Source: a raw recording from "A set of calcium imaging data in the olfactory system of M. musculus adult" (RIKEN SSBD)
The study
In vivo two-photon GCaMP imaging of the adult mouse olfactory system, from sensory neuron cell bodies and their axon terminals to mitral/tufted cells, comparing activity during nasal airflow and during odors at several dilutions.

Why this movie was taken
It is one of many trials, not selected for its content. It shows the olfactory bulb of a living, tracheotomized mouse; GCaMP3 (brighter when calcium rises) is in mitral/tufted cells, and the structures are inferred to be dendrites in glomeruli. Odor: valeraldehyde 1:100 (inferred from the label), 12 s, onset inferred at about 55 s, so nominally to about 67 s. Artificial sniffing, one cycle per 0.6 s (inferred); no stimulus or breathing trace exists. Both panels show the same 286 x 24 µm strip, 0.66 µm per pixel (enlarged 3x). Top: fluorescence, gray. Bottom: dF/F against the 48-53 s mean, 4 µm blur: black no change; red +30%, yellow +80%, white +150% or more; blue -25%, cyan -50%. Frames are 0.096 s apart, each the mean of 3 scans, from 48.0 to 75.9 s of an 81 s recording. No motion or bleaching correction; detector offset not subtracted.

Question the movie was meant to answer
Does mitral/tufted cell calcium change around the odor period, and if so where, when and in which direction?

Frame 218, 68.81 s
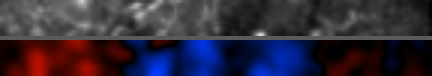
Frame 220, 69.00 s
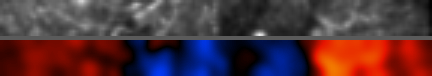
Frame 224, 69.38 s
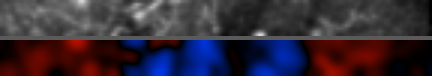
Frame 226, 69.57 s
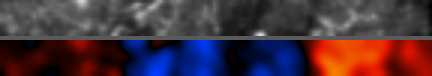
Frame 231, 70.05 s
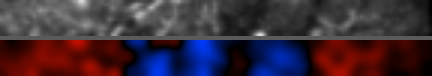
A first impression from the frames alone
Sniff-paced output returns about ten times larger after the odor than before it, and lasts for seconds. Before the odor these dendrites ripple by only about 3-4% either side of their mean. During the nominal odor they fall silent near -10 to -13%. From 67.85 s, just after nominal offset, they pulse about every 0.6 s. Crests grow over about four sniffs (+6%, +30-35%, +45%, +50-65%), plateau until about 73.5 s, then shrink slightly. A growing, sniff-gated train is unlike a single passive rebound. It could be a lasting gain increase for airflow input, inhibition lifting, receptors leaving adaptation or block as odor thins, or a residual low concentration that suits this receptor better than the full dose. My summary records the same train in three other trials; these frames cannot show that.

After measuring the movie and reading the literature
Sniff-locked glomerulus signal returns as the odor fades
In four of four trials, one part of a mouse's smell centre that a strong odor first excites and then quiets starts pulsing with every sniff again just after the odor nominally ends, for at least the eight seconds filmed, and its early pulses are probably timed like odor responses rather than like the response to plain air.

First, what could not be tested: odor at the nostril, lower dilutions, blank trials and sensory axons were unavailable, so the cause is inferred. All four trials are one field, one odor, one dilution.

What is seen. In 4 of 4 trials the far neuropil, probably dendrites of one or two glomeruli, ripples weakly with each artificial sniff, responds at odor onset by +122 to +129%, then falls below baseline and nearly stops rippling. Between 67.75 and 68.04 s, just after nominal odor end, it restarts. In the main trial crests run +5, +32, +42, +50, +52, +54%, hold to about 74 s and fall to +36% by 75.7 s; maxima elsewhere are +52 to +65%. The pulses are 4-6 times the pre-odor ripple, not ten, riding on a raised floor. Border shows no train, patch at most a weak one (0.020-0.027), and drift is small. Three-scan averaging, blur or excerpting could not create it, though the clip hides when it ends.

What it means. Sniff timing helps choose. If plain air were simply amplified, returning pulses should peak where the air ripple peaks. The early train (69-71 s) instead leads it, nearer to odor pulses, in 4 of 4 trials for sniff clocks of 1.655-1.669 Hz; the pooled pre-odor clock is 1.665 Hz (1.662-1.669), giving a lead of about 0.10 s. Weak odor pulses already lead, so size alone is not the reason. Against this, mid neuropil alone gives 1.671 Hz, where only 1 of 4 early trains favours odor; and the late train (73.5-76 s) is undecided, 4/4 at 1.665 but 0/4 at 1.669. Timing probably slides toward air timing as the train ages, which a thinning odor or growing air drive could both produce. The return is not a mirror of the decline: at similar mean its pulses are larger. Left and mid pulsing collapses in 4 of 4 trials as the far train starts.

My reading (about 55%): a sensitive glomerulus, overdriven by 1:100 valeraldehyde, re-enters its range as vapour clears, while less sensitive neighbours drop out. Release from inhibition or rebound is about 20%, airflow gain about 12%.

In print. The nearest paper opened, PMC8474650, reports on-and-off responses in 28/500 mitral/tufted glomerular measurements; PMC4219419 occasional mitral off responses; PMC11908152 output falling above an optimal concentration. The likely source paper could not be read. What remains new is sniff-by-sniff growth and probable odor timing in one field: a measured new case of a known kind. A photoionization trace with lower dilutions would decide: weak valeraldehyde should reproduce the train during odor.

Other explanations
Release from lateral inhibition, or mitral/tufted rebound shaped by sniffs, no residual odor needed: about 20%. For: restart coincides with loss of left/mid pulsing (4/4) and begins below baseline; off responses were reported in output but not input glomeruli. Against: growth continues about 3 s after left/mid pulsing has gone, lasts at least 8 s; odor-like early timing (clock-dependent).
Lasting gain increase for plain airflow: about 12%. For: late pulses approach air timing; at a 1.671 Hz or faster clock even early pulses do. Against: early timing in 4/4 trials up to 1.669 Hz. A gain change that also advances timing is not excluded.
After-discharge or bound ligand with no vapour: about 7%. Cannot be separated from residual vapour here; a purely intrinsic discharge should not follow sniffs.
Second odor pulse or flow surge at valve closure: about 5%. Against: left/mid, which respond to this odor, go quiet; growth is gradual. No flow record.
Artefact: about 1%. Averaging three scans (0.096 s) lowers a 0.6 s rhythm by only about 4% (calculation) and cannot create one that is absent in neighbouring regions. Unsubtracted detector offset shrinks dF/F but not the pre/post ratio. Blur can spread the train into the patch edge. The excerpt ends at 75.9 s, so total duration is unknown.

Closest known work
Nearest: PMC8474650 (opened, passages): mouse mitral/tufted glomerular calcium; 28/500 output measurements with on and off responses, 2/500 off only, complex responses not seen in input. Same: on-then-off response in output glomeruli. What is left as new: sniff-resolved growth of the off response and its probable odor timing, in one field.
PMC4219419 (opened, passages): mitral cells occasionally show off responses; none in almost 1000 external tufted cell-odor pairs. Differs: somata.
PMC11908152 (opened, passages): nearly half of mitral/tufted glomeruli respond less above an optimum concentration, more so in sensitive ones. Same idea as the proposed mechanism; it states that the drop is not a rapid adaptation, unlike the on-then-silent course here; post-odor responses not found in the passages read. It cites Lecoq et al. 2009 (PMC6666444; not available).
PMC6397952 (opened, passages): some mitral/tufted cells signal concentration decrements sniff by sniff. Differs: spikes, concentration steps.
PMC3578271 (opened, passages): off responses in juxtaglomerular neurons.
PMC3610170 (opened, passages): apparent offset responses from sniff bursts in awake mice.
PMC4585128 (opened, passages): long odor exposure lowers later responses for minutes through peripheral adaptation, the opposite direction to a gain increase.
PMC13116878 (opened, passages): summarises airflow-driven activity and cites Iwata et al.
PMC8059884 (opened, passages): diverse slow glutamate input dynamics.

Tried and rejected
Gray-panel dF/F gives about twice the size (crest +1.13) because display black level is subtracted; used only for shape and artefact checks.
Lock-in at the post-odor frequency (1.654 Hz) exaggerated the phase shift to about 140 degrees. Fixing 1.661 Hz (0.13-0.17 s lead) was also too confident; the bootstrap and clock scan replace it, narrowing the claim to the early train.
'Return is the decline in reverse': tested in a check and not upheld at matched mean.
Motion, focus, global gain: rejected.
PMC3098702 and PMC3761593 could not be opened.

